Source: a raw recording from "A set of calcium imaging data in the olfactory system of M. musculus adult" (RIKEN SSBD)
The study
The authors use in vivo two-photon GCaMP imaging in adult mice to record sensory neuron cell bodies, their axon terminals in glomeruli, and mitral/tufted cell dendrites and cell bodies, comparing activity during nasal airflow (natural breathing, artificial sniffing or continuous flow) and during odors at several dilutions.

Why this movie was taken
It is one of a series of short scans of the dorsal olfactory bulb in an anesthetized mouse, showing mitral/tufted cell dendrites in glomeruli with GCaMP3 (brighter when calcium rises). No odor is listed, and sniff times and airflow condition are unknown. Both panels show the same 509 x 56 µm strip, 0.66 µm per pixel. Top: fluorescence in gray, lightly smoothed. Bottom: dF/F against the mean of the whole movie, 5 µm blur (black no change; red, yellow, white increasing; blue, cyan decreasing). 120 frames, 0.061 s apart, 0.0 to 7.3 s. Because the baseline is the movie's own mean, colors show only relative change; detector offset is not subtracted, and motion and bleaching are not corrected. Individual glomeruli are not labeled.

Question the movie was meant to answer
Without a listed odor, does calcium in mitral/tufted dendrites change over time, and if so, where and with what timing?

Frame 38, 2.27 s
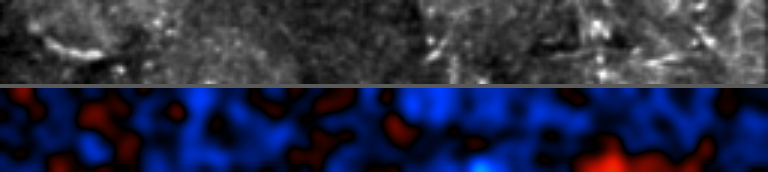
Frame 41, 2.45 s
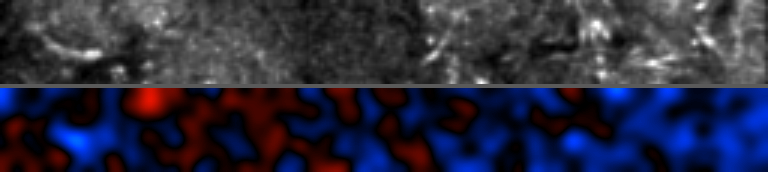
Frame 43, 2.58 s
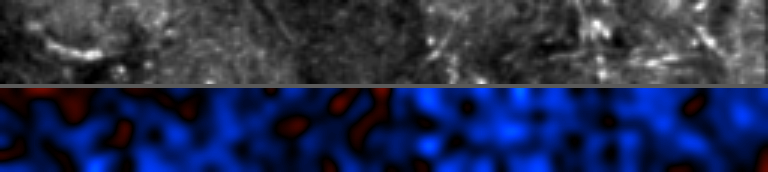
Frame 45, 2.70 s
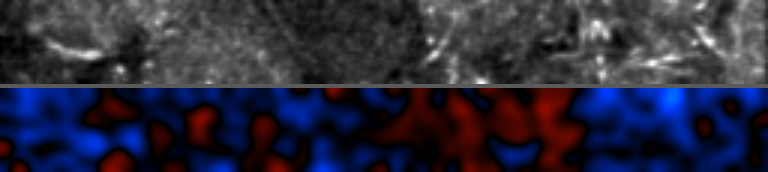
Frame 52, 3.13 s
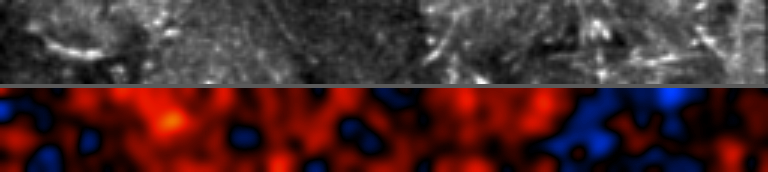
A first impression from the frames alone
Far-end tuft fires rarely, but possibly at a fixed late phase of its neighbour's beat. Seen: two local transients, peaking at 1.84 and 6.44 s, with little sign of the beat between them. Both peak about 0.15 s after a crest of the other compartment, a little under half a cycle. They are 4.6 s apart, close to 13 beats of 0.35 s. Inference: these tufts may get a drive on each breath that rarely crosses threshold, so they skip cycles yet keep phase; spontaneous bursts with chance timing fit two events equally well. The first event is still strong at 2.09 s, on the next shared crest, which could be slow decay or a second small input.

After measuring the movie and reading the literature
Rare tuft events share the beat's timing
In an anesthetized mouse's olfactory bulb, a patch of dendrites that barely joins its neighbours' 2.8-per-second rhythm lit up strongly only twice in seven seconds, both times starting near a crest of that rhythm, and five rare events in two other movies began at a similar point.

Two tests that the proposed mechanism needs are missing or came out against it. No breathing trace exists, so calling the 2.8 Hz beat breathing is inference. And the far patch shows no significant late rhythm between its events: about 1%, early in phase, p=0.09, falling to 0.3% after background subtraction. Calcium need not report subthreshold voltage (established knowledge), so this is not a refutation.

What is seen is clear. In a field beating at 2.82 Hz, the neighbour crests 20 times at 0.355 ± 0.025 s intervals. The tuft patch at the right edge stays nearly flat and fires two large transients, +26% at 1.84 s and +19% at 6.44 s, about 10 and 8 times its quiet-frame noise. They fill the same compartment, stop sharply at its left border, and occur without lateral shift or clear loss of focus.

The first reader proposed that the events skip cycles but keep a late phase. Both peak about 0.12 s after a crest, and both begin around it (340 and 40 deg). Two events sampled at 62 deg per frame cannot establish locking. I therefore applied one detector to weakly beating areas of all four movies, with a beat reference excluding the area itself.

At the main setting, 7 of 7 separate events in 3 of 4 movies start within 60 deg of the same phase (p=0.0006), including 5 from two other fields (p=0.005). At looser thresholds it is 8 of 11 and 13 of 18, and the fourth movie contributes off-phase events. Across 40 detector settings the pooled clustering always holds at p<0.05; without the main movie it holds in 25 of the 26 settings with at least four events. These settings share events, so they are a robustness check, not independent proof. A stricter null that rotates each movie as a block gives p=0.024, 0.096 and 0.007. Events inserted at random times did not cluster, and another movie's beat removed clustering. I treat phase bias as likely in these movies, and as untested in other animals or conditions.

The plateau at 2.09 s, on the next crest, could be a second input; it is one instance.

Respiratory coupling of mitral/tufted cells without odor is well known, and silent membrane oscillations with breathing-locked spiking are described in rats. What may be new is rare, phase-kept calcium events in tuft areas with little visible rhythm: a new case of a known kind. The source paper could not be read. Minutes of imaging with a respiration trace would settle it.

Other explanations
1. Spontaneous bursts with chance timing. For: two events whose phases differ by 25-60 deg are common by chance (inference); no significant hidden rhythm in this patch; the movie-block null is only p=0.024 to 0.096 at two settings. Against: the same phase in two other movies. About 20-25%.
2. Leak of the shared beat shifts measured times. For: weak in-phase beat in the patch. Against: insertion simulations show no bias; leak is 0.6-2.6% against events of about 20%. Under 5%.
3. Motion, edge or scan artefact. For: the patch is at the frame edge; event 2 falls to half in about 0.06-0.10 s, fast for GCaMP3 (established knowledge). Against: no lateral shift here or in _85 and _31 (max 0.2 enlarged px), fine contrast of the adjacent branches stays within 2 robust SD, one compartment only, similar events mid-frame elsewhere. Contrast is only a proxy, so axial motion is not fully excluded. About 5%.
4. A different cell or glomerulus class with low rate and its own preferred phase. Published M/T phase differences allow this; it is compatible with the best explanation and not separable here.
5. 2.09 s as a second input. The plateau on a shared crest fits, and _31 has a two-peak event one beat apart (3.01 and 3.31 s). One instance; irregular decay or noise is also possible.

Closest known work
Nearest: PMC3704675 (opened): model and summary of 'silent' oscillations in rat mitral cells, flat resting potential with respiration-synchronous discharge. Same idea of phase-kept firing without a visible beat. Left as new: calcium events filling a tuft area, rare, at one beat phase in three fields.
PMC3432043 (opened in passages): intracellular M/T recordings in anesthetized rats; respiration-synchronized spiking always accompanies a slow membrane oscillation, unsynchronized spiking never does. Single-cell voltage, not tuft calcium.
PMC7378796 (opened in parts): GCaMP6f in mouse M/T cells without odor; 67.5% of tufted and 17.8% of mitral cells sniff-lock, with different phases. Inhalation-triggered averages; the passages read do not analyse rare skipped-cycle events.
PMC5179112 (opened in passages): M/T bursts follow the inhalation-exhalation transition, timing unique to each cell; respiration gates sensory input.
PMC6597857 (opened in passages): clean-air inhalation responses are rare (9.5% of superficial tufted, 0 of 89 mitral cells).
PMC3610170 (abstract only): M/T population dynamics relate to sniff timing.

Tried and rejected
Display error or processing: gray and color panels agree (correlation 1.00). The raw scans were not available; spatial smoothing and whole-movie-mean dF/F cannot create a two-event time course or set its phase, but the 0.061 s sampling blurs phase by about 62 deg. Lateral motion rejected.
Went against the reading: hidden late rhythm in the far end not found (residual is early-phase, p=0.09, gone after background regression); inserted late rhythms of 1.5-2% would have exceeded the null limit. Looser thresholds add off-phase events (286, 261, 303, 309, 219 deg). Peak phases of events outside the main movie cluster less than half-rises (p=0.053 and 0.070 at two settings). The movie-block null reaches only 0.096 at one setting. Phase-randomised surrogates rarely produced enough events, so that test is uninformative about phase.
Small bumps at 1.04 and 1.41 s before event 1 (0.5-1.65 s: 3.0%, lag 45 deg) span about three cycles and were found after the fact: not claimed. The 13-beat interval adds nothing beyond the phase match. My hand-drawn ROI phase table was replaced by rule-based detection.

